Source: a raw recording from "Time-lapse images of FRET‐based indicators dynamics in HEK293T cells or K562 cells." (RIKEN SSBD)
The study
Clustered protocadherins are cell-surface adhesion proteins involved in neuronal self-recognition. The authors tag them with FRET donor or acceptor in the ectodomain to test binding between cells, comparing original and optimized linkers and matched and mismatched pairs.

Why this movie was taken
One of several recordings of a matched pair. Two separately transfected live HEK293T populations were mixed and imaged 24 h later. One expresses a mouse γB2γA3 chimera (γB2 with EC2-EC3 from γA3) with mTurquoise2 in EC1, the other the same chimera with Venus in EC5; both lack the intracellular domain and have optimized linkers. Single confocal plane, 60x, of one cell-cell contact. Top, cyan: donor (405 nm excitation). Bottom, yellow: acceptor, excited directly at 515 nm, not a FRET channel. Same 27.6 x 7.2 µm field in both, 0.046 µm per displayed pixel. 60 frames, about 1.04 s apart, 0 to 61.6 s. Between frames 10 (9.4 s) and 11 (10.5 s) a 515 nm pulse was aimed at an undrawn 2.8 µm circle, about 36% from the left and 52% from the top of each panel. Lightly smoothed, fixed contrast per channel, no drift or fading correction; temperature unknown. In this assay, donor brightening in the bleached spot would indicate FRET there.

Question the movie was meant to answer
How do donor and acceptor signals at the contact, inside and outside the targeted spot, compare before and after the pulse?

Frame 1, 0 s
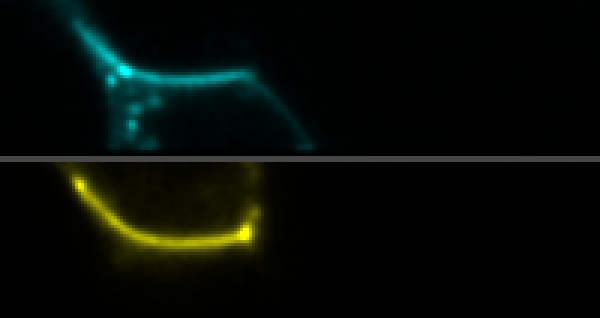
Two HEK293T cells are pressed together and hold the same protocadherin at their shared border. The donor cell lies below the contact and carries mTurquoise2 in EC1; the acceptor cell lies above it and carries Venus in EC5. In structural work on clustered protocadherins, EC1-EC4 of partners on facing cells bind antiparallel, EC1 to EC4 and EC2 to EC3, with EC2-EC3 setting much of the specificity. Both chimeras carry γA3 EC2-EC3, so they should match, and binding should bring the donor's EC1 close to its partner's EC5.

Before the pulse, both proteins line the same curved interface. At its far end the membranes part: the donor cell's edge bends away downward and the acceptor cell's rises, each much dimmer than the junction. That enrichment fits trans-binding that traps molecules at the contact, though overlap at this resolution cannot show nanometre proximity. Donor puncta inside the lower cell, without obvious Venus counterparts, are probably secretory or endocytic vesicles.

The pulse will destroy Venus on a short stretch of this junction. If Venus is drawing energy from bound mTurquoise2, the donor should brighten there and not elsewhere along the contact; how Venus then refills will report how mobile the acceptor is.

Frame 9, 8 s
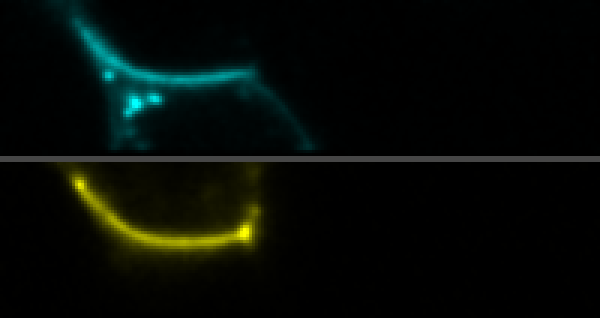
The junction holds steady while the donor cell moves membrane cargo behind it. A bright mTurquoise2 punctum lay against the contact and had shifted only about 0.3 µm along it by 4 s. At 5 s it sits at the inner face of the membrane, at 6 s it has left and lies about 0.7 µm away, and by 7 s it has joined dim puncta there to make a bright cluster whose centre is about 1.4 µm from the docking site. By 8 s the cluster has stretched into several spots. The intermediate position favours one vesicle or tubule leaving the contact at about 0.7 µm/s, probably motor-driven along microtubules, over a new structure entering the focal plane, although merging spots cannot be told from overlapping ones. So the spot was more likely a docked carrier than a junctional cluster of protocadherin.

No matching Venus spot travels with it, so there is no sign of acceptor being pulled in with the donor.

Along the contact, both proteins keep their pre-pulse distribution, giving a stable baseline. These vesicles lie outside the target, but such traffic could mimic donor brightening if it crossed it.

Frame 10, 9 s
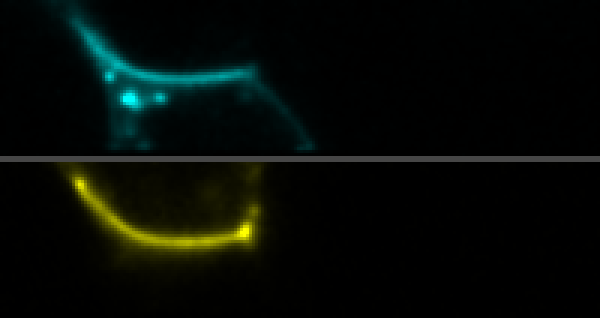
The donor cell's membrane carriers keep rearranging while the junction itself stays put. The stretched cluster of mTurquoise2 spots has drawn into one brighter, compact body with a short tail, about 0.4 µm from where its main spot lay. Its neighbour, now dimmer, has moved roughly 0.3 µm the opposite way, toward the middle of the cell. Such divergence suggests separate carriers, or a tubule pulling apart, rather than drift of the whole cell. The compact body could be two spots merging or simply overlapping. The rapid run away from the contact has given way to shorter local movements, while the small punctum beneath the membrane barely moves.

At the interface, mTurquoise2 shows no change beyond frame-to-frame flicker, and Venus has lost only about 5-9% since the start, a slow fade probably caused by imaging light, so this last moment before the pulse is a fair baseline. The target covers the stretch of junction toward the parting membranes, more than 1 µm from the nearest bright carrier. The bright Venus accumulation at the junction's end lies near the target's edge and may be only partly bleached.

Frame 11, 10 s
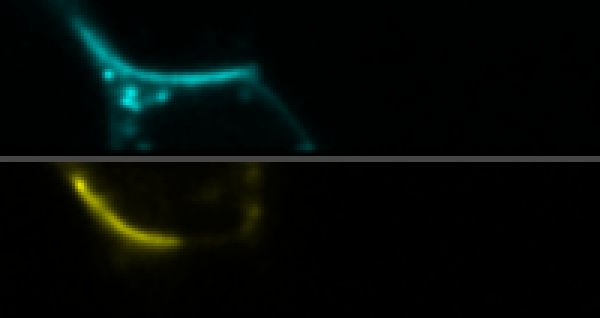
The pulse has destroyed about 90% of the acceptor cell's Venus fluorescence along roughly 3.5 µm of the junction, up to its far end, while the unbleached stretch beside it stays bright. The mTurquoise2 line still runs unbroken through the gap, so the contact has not come apart: the acceptor protein is probably still there, with its fluorophore dark. The bright Venus accumulation at the junction's end went dark too, so my expectation that it might be only partly bleached was wrong.

In the same stretch mTurquoise2 is about 20% brighter, with no similar rise along the rest of the contact, and the rise is smaller at the margin where Venus is only half lost. That graded match is what is expected if Venus had been drawing the donor's energy. The bright carriers stay outside the target; only a faint punctum lies beneath its far end, too dim to explain a rise along the whole stretch. A cyan-emitting Venus photoproduct remains possible, but in two mismatched recordings of this dataset an equally deep bleach raised the donor by only about 4-8%, so it is unlikely to explain most of the change. Persistence in later frames is still needed.

The bleached edge nearest the intact Venus is still sharp, so little acceptor has spread in by this frame.

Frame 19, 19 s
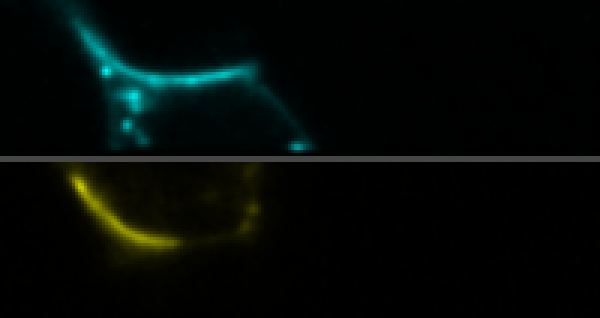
The acceptor stays locked in place: nine seconds after the pulse, the boundary between intact and bleached Venus is almost as sharp and has not advanced. A freely diffusing membrane protein would usually spread a micrometre or more in this time, so most junctional acceptor is immobile. Trans partners and zipper-like arrays are one candidate; a related γB4 lacking its intracellular domain forms ordered zigzag arrays at contacts between HEK293 cells [PMC11830823]. However, acceptor in mismatched recordings of this dataset refills as little, so matched binding to this donor cannot be assumed to be what holds it. Venus in the gap remains very faint.

mTurquoise2 in that stretch stays 20-25% brighter. This persistence favours lost FRET over flicker. A small punctum beneath the target's far end sharpens at 11-14 s and is gone by 16 s; the junction's brightness outlasts it, so that carrier does not explain the rise.

The donor cell's cargo keeps moving. The main cluster splits, and one spot travels about 1 µm deeper by 16 s and stalls. Another carrier reaches the underside of the contact at 17 s and merges with it by 19 s, leaving a brighter patch just outside the target: probably docking or delivery of donor protein. A new punctum also appears at the free membrane's lower end from 17 s.

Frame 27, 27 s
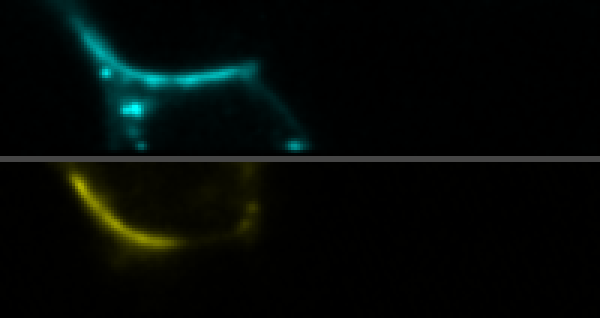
The junctional acceptor still holds its place 17 s after the pulse: the edge of the intact Venus has not advanced and the gap remains nearly dark. The unbleached Venus has faded to about 84% of its starting level, probably from imaging light, which could hide a little refilling. mTurquoise2 in the bleached stretch keeps its gain of about 25%, so lost FRET remains the favoured reading.

The donor cell's cargo is busier. A small carrier appears under the contact at 23 s, just outside the target, and at 24 s a flare lies about 0.7 µm farther along, on the patch of junction that has been brighter since 19 s. This is probably one vesicle running along the membrane. The flare dims by 25 s, but the patch remains and is no dimmer than before, so the vesicle may have docked or added donor protein there; leaving focus could also end the flare. Deeper, the main cluster compacts and drifts about 0.6 µm inward. Between 24 and 25 s the spot below jumps about 0.5 µm to the cluster's side, so the two have probably met; the paired shape suggests docking rather than complete fusion. The punctum at the free membrane's lower end stays bright.

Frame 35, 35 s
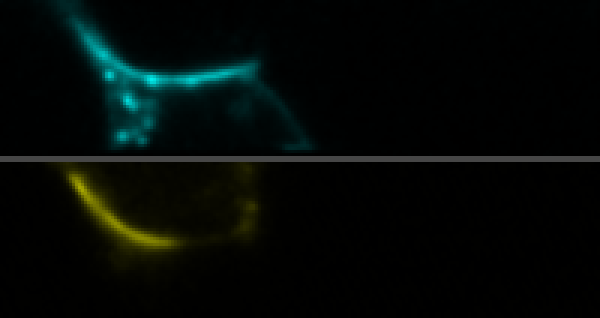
The junctional acceptor remains immobile 25 s after the pulse: the intact Venus ends at the same place and the gap holds only its faint trace. mTurquoise2 there stays about as bright as before, still favouring lost FRET.

The donor cell's paired cargo body, compact at 28 s, has broken up by 29 s. One spot lies about 0.7 µm nearer the membrane and another has appeared deeper, which supports docking over complete fusion. The brighter patch of junction just outside the target, present since 19 s, strengthens again from 27 s to a plateau at 30-35 s, about 60% above the neighbouring contact. It began to brighten before the cargo body broke up and never left its place, so no run of cargo to it is seen. It may be donor protein delivered and held there, or a docked carrier. The patch lies beside the target, where Venus is largely intact, so it is probably not unquenched donor.

From 32 s another carrier enters from deeper in the cell, moving about 0.5 µm toward the contact by 35 s. The punctum at the free membrane's lower end fades abruptly at 34 s, probably leaving the field or focus. A faint patch gathers below the target's far end at 33-35 s, too dim and deep to explain the earlier junctional rise.

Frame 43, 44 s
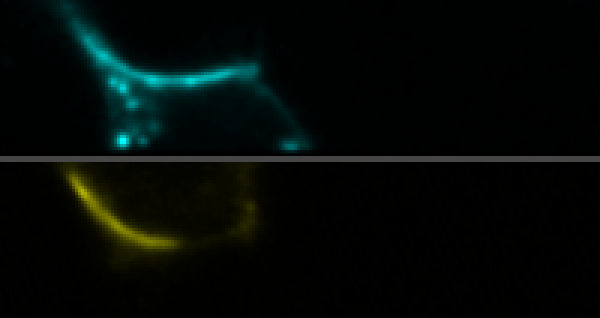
The junctional acceptor is still immobile 34 s after the pulse: intact Venus ends at the same point, has faded to about three quarters of its starting brightness, probably from imaging light, and barely refills the gap. mTurquoise2 there holds about the same brightness, still favouring lost FRET, although a local bright spot just inside the target's near edge could be clustered protein or a docked carrier.

The donor cell's main cargo body stretches sideways by 37 s and separates between 39 and 40 s. One part jumps about 0.4 µm toward the contact and then creeps, while the other stays behind, suggesting that one of two docked carriers, or part of a tubule, was pulled away. The punctum under the membrane shifts about 0.3 µm inward, leaving the two close but distinct. The bright patch outside the target dims partly after 35 s but stays about 40% above its neighbouring contact. That persistence fits donor protein added to the junction, or a carrier that has stayed docked, better than passing cargo.

At the free membrane's lower end, a punctum regains brightness, supporting earlier loss from view. One deep carrier brightens sharply only at 44 s, so merging or a focus shift remains open.

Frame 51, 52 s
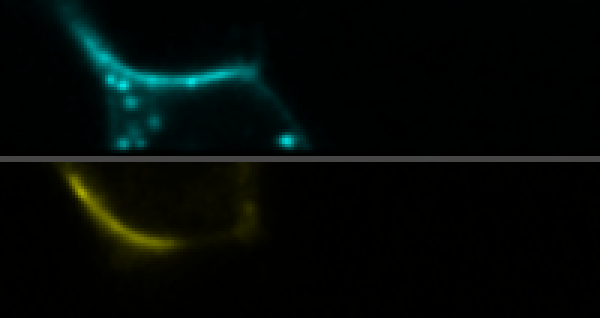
The donor cell sends a fresh cargo carrier inward through cytoplasm that had looked empty. A bright mTurquoise2 body appears at 47 s, about 2 µm below the contact. It becomes elongated as it moves about 0.4 and then 0.7 µm per frame, deeper into the cell and away from the free edge. By 49 s it is dim, and by 51 s essentially gone. This is probably a microtubule-borne vesicle or tubule crossing the focal plane; where it came from cannot be seen. It stays below the target.

The deep carrier's flash at 44 s lasts only one frame, so lasting fusion is unlikely. Two puncta near the contact merge into one by 45 s and are separate again by 49 s, again suggesting docking or overlap. The free-edge punctum brightens and shifts about 0.3 µm inward.

At the junction, the Venus boundary is unmoved 42 s after the pulse and the gap stays nearly dark, while mTurquoise2 keeps its brightness. The bright junctional spot also stays put, which makes clustered protein or a stably docked carrier more likely than passing cargo.

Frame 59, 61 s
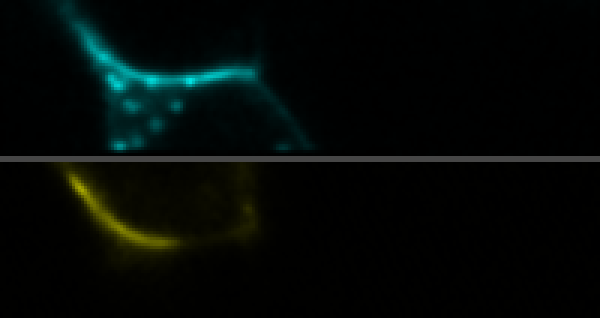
The junctional acceptor remains as immobile as when it was bleached: 51 s after the pulse, intact Venus stops at the same place and the gap is barely refilled, by only about five percentage points once imaging fade is allowed for. mTurquoise2 there keeps its gain of about 20-25%. A lasting donor rise with lasting acceptor loss is what broken FRET between bound partners predicts, so FRET across the contact remains the best reading. The immobility is separate evidence and weaker for binding, because acceptor in mismatched recordings of this dataset also fails to refill. This movie alone cannot exclude a stable photoproduct.

The donor cell's trafficking continues. A carrier, absent at 57 s, appears at 58 s about 1.4 µm beneath the contact, then moves about 0.8 and 1.0 µm in the next two frames, parallel to the membrane and toward the other carriers. That speed and direction suggest a microtubule motor, and the carrier stays too deep to brighten the junction. The free-edge punctum fades abruptly after 58 s, probably leaving the field or focus. Two puncta near the contact draw together by 58 s, but their earlier separations argue against assuming fusion.

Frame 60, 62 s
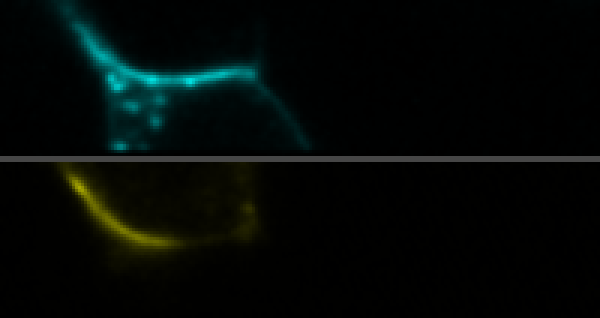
The donor cell keeps hauling cargo right up to the last frame. The mTurquoise2 carrier seen crossing beneath the contact at 61 s is probably the one now about 0.7 µm farther along, still heading toward the other puncta but angling slightly toward the membrane. Three successive steps of 0.7-1.0 µm in roughly the same direction strengthen the case for motor-driven transport along a microtubule rather than random drift. It ends about 1 µm below the junction and outside the target. The spot beneath it moves only about 0.15 µm, so neighbouring carriers are not moving together. A deeper, dim punctum nearly disappears, either shifting inward or leaving focus.

The junction does not follow this traffic. Intact Venus still ends at the same place, the bleached stretch is barely refilled, and mTurquoise2 there holds its brightness. Cargo moves within a second while the junctional acceptor has stayed put for 51 s; it is held by something, with trans partners, cis assembly or another anchor all possible. Lost FRET remains the favoured, though not exclusive, explanation for the donor rise.

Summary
Two HEK293T cells adhere through the same protocadherin chimera, whose γA3 EC2-EC3 should match across the contact. Both proteins line the junction and are dimmer on the free membranes, which fits trans-binding that concentrates them there. Through 9 s, the junction was steady. At 10 s, the pulse had removed about 90% of Venus from roughly 3.5 µm of junction, including a bright accumulation at its end. The mTurquoise2 line stayed continuous and became about 20% brighter there, as expected if bound acceptors had been quenching it. From 10 to 62 s, the edge of intact Venus did not advance and the gap barely refilled, while the donor gain persisted. Most junctional acceptor is therefore immobile on this timescale; what holds it is not shown. Meanwhile, mTurquoise2-bearing carriers in the donor cell moved, split, met and separated within seconds: away from the contact at 5–8 s, to the contact at 17–19 s, leaving a lasting bright patch beside the target, through deeper cytoplasm at 47–51 s, and beneath the contact at 58–62 s.

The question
Before the pulse (0–9 s), the donor is stable along the contact and Venus fades by only 5–9%. Afterward, Venus in the spot is about 10% of its earlier level and stays near there to 62 s; outside, it remains but fades by about 30%, probably from imaging. In the spot, mTurquoise2 steps up about 20% at 10 s and holds at 20–25%, with no comparable step outside, and along the contact the size of the gain follows the local loss of Venus. That pattern supports FRET, and hence trans-binding. In the same dataset, three other matched recordings or this one show a first-frame donor step of about 15–29% relative to the unbleached contact, and two mismatched ones about 4–8%, so a cyan-emitting Venus photoproduct probably explains only a small part. These are few recordings. Local bright spots on the junction add to the donor signal, and an acceptor-only bleach is still needed.

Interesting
1. The Venus boundary stays sharp for 51 s although the protein lacks its intracellular domain. Refilling was about 5%, but it was also only about 3–5% in the two mismatched recordings, so matched trans binding to the donor need not be the cause. Cis assembly, acceptor-acceptor contacts or another anchor could do it; γB4 without its intracellular domain forms ordered arrays at contacts [PMC11830823]. The immobility is fairly certain, its cause is open. Compare recovery on free membrane and in trans- and cis-interface mutants.

2. Donor carriers crowd beneath one side of the contact without obvious Venus counterparts, and the junction brightens locally where carriers arrive at 19 and 24 s. The brightening lasts to the end of the movie, so it may be delivery of donor protein or stable docking. The acceptor may not be internalized with the donor, but yellow fluorescent proteins are sensitive to pH [PMC5607329], so acidic compartments could hide it. The traffic is clear; its identity and direction of supply are not. Use a pH-resistant acceptor, Rab markers, surface-pulse labelling and nocodazole.

3. The Venus accumulation at the junction's end had no equal mTurquoise2 peak before bleaching, and none appeared afterward; the donor gain there was about the same 20% as along the rest of the bleached stretch. It may be acceptor not bound to donor, such as folded membrane or a cis cluster, yet it did not refill. Confidence is low from one plane. Test with z-stacks, a membrane dye and donor lifetime imaging.

